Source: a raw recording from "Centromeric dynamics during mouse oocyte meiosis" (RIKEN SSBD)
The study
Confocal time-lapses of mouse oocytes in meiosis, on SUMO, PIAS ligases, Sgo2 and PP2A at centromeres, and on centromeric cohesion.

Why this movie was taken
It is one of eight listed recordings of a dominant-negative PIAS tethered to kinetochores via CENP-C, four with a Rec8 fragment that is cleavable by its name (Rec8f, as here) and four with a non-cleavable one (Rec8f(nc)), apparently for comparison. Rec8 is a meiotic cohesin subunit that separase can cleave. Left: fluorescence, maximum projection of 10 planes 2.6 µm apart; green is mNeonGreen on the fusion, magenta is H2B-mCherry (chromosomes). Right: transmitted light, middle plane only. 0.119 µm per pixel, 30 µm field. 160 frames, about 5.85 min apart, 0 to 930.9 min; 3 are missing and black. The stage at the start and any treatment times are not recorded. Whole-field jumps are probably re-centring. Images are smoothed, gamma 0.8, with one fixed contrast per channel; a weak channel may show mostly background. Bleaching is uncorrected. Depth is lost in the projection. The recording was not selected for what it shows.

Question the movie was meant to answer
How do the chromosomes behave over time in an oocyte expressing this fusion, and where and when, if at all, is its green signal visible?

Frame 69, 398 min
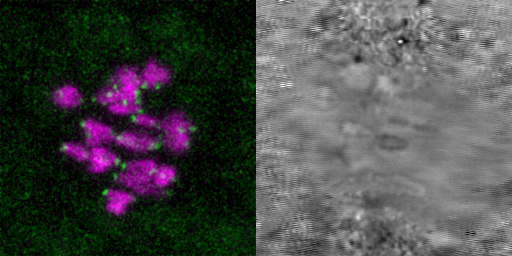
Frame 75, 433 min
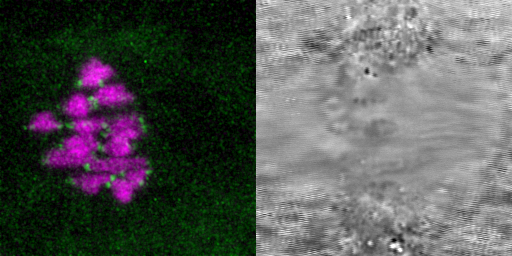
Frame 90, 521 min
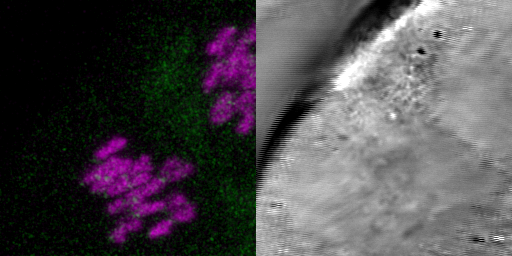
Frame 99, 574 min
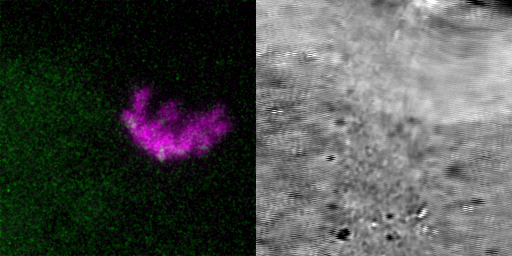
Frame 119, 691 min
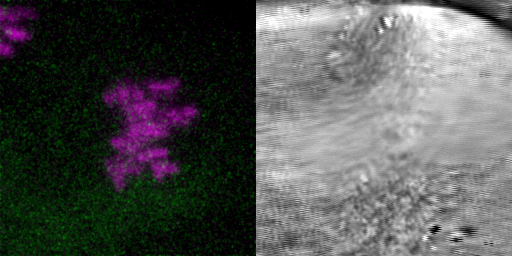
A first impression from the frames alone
Kinetochore-bound fusion drops abruptly at anaphase I, while a fraction stays bound. Seen: foci are bright at 504-509 min and fall to about a third by 521-539 min, while H2B falls only by about a quarter. Faint foci persist on the leading edge of the crescent to about 597 min. Known: separase becomes active at anaphase and can cut Rec8. Inference: by its name, the Rec8 fragment links mNeonGreen-PIAS to CENP-C, so cleavage could release it. The residue is as interesting as the drop: it could be uncut fusion protected at centromeres, in the way Sgo2-PP2A protects native Rec8. However, foci also drop in the companion non-cleavable recordings (to 0.4-0.5, against about 0.3 here), so part of the fall must have another cause, such as depth, geometry or kinetochore remodelling.

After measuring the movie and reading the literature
Kinetochore tag dims sharply as homologs part
In six of six mouse eggs examined, the glowing protein tied to the kinetochores dims sharply when paired chromosomes separate, including three eggs whose tether should not be cuttable, so the dimming alone does not show that separase cut it.

The tests that would settle the cause cannot be run on these files: no second tag on the CENP-C side, no z-stacks, no separase inhibition, no Sgo2 loss. What can be compared, a cleavable with a non-cleavable linker, does not separate reliably.

What is seen is firm. As homologous chromosomes part, the mNeonGreen foci at the kinetochores dim within about 12 min, to 0.36 of the previous level in the main movie or 0.50 with a longer baseline; H2B is at 0.73. Ordinary two-frame changes in 34 pairs never went below 0.60. A residue sits on the convex edge of the crescent until about 615 min.

The drop occurs in 6 of 6 oocytes: three cleavable (0.36, 0.37, 0.29) and three non-cleavable (0.49, 0.52, 0.60). A linker that should not be cut therefore does not prevent a fall to about half. Non-cleavable foci return to 0.87-1.02 of metaphase in telophase, so part of their drop is apparent.

Some added cutting in the cleavable oocytes is plausible. All three drop more in the first frame, and recover somewhat less on average in telophase (p 0.1). Against it, one frame later the order is gone (p 0.75), H2B correction gives p 0.15, and at 40-60 frames the cleavable foci are no dimmer (0.30, 0.36, 0.58 against 0.46, 0.20, 0.29; p 0.85). The first-frame result (p 0.05, the minimum with three against three) is one of about ten uncorrected comparisons.

The projection could contribute. Planes are 2.6 µm apart, chromosomes move fast, and sets touch the field edge. A simulated blur of 2 px halves the foci while leaving median H2B unchanged, so H2B correction cannot exclude it; yet H2B fine contrast does not fall at separation. Black-level clipping changes foci by at most 4%. Averaging frames hides the first-frame difference, and choosing that frame creates it.

Protection of the residue by Sgo2-PP2A is untested. Uncut reporter, newly bound fusion and bleed-through do as well, and cleavage itself is not shown.

Separase sensors on histones, including a Rec8 one, are known to release their fluorophore around anaphase I in mouse oocytes (PMC12017502); the worm CPAR-1 study shows the controls needed (PMC4412405). The likely source, Ding et al. 2018, was found only as a citation and could not be read; its title and these file names suggest that release at anaphase is the experiment's premise (inference). What remains is a caution: focal dimming at anaphase is not by itself a cleavage readout.

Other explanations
A. Shared fall, no detectable cleavage (0.4). For: 3 of 3 non-cleavable oocytes drop to 0.49-0.60; non-cleavable foci come back to 0.87-1.02 of metaphase at frames 7-13, so part of their drop is apparent, not loss; no difference by MII. Against: the first-frame drop is largest in all three cleavable oocytes.
B. Cleavage as main cause (0.1). For: timing, construct name, known separase activation. Against: the non-cleavable drops; equal MII levels.
C. Residue protected by Sgo2-PP2A (below 0.1). For: a residue exists. Against or untested: equally explained by incomplete cutting of an over-expressed reporter, newly bound fusion, bleed-through or no cutting at all; no Sgo2 readout.
D. Blur or focus. For: 2 px of blur gives the observed size and leaves median H2B unchanged. Against: H2B fine contrast does not fall at separation in any of the six.
E. Bleaching: foci decline slowly (1.4-1.6 times over 20-30 frames); too slow for the step. Clipping: excluded.
F. A second fall at about frames +15 to +25 in 6 of 6, both constructs; probably de-clustering and sister-kinetochore splitting (inference).

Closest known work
Nearest, PMC12017502 (opened by search words): histone-fused Scc1 and Rec8 separase sensors in mouse oocytes; eGFP leaves the chromosomes when the sensor is cut around anaphase I. Same: linker type, live mouse oocyte, timing. Differs: histone tether and a second colour on the retained side. Left as new: only that a kinetochore-tethered version dims with either linker, which is a caution about the measure, not new biology.
PMC12436617 (opened by search words): similar chromosome-bound Scc1 sensor; cites Ding 2018 for SUMO/PIAS after anaphase I. Differs: no kinetochore tether.
PMC4412405 (opened by search words): GFP::CPAR-1 lost abruptly at anaphase I in C. elegans, with a tag on the other side and a site mutant that keep the signal. Differs: species, substrate, and it has the controls missing here.
PMC8629431 (opened by search words): separase cleavage of centromeric REC8 in mouse meiosis I. Differs: endogenous cohesin.

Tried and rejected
- Shifting the time zero, minimum of frames 0-2, and windows to frame 60: only frame 0 separates the constructs.
- Integrated green over H2B: telophase over metaphase 1.1, 1.5, 1.5 (cleavable), 1.7, 3.2, 2.7 (non-cleavable). Same direction as cleavage, but dominated by ring background, haze and bleed-through (negative before nuclear breakdown, L26 baseline unreliable); it also does not fall overall in any oocyte. Not relied on.
- Whole-field noise subtraction fails where background is clipped black; replaced by a ring.
- Clipping (0-4% effect), saturation and bleaching as cause of the step: rejected. Blur: not rejected.
- Border contact: in frames 0-2 every movie has sets touching the field edge in at least one frame.

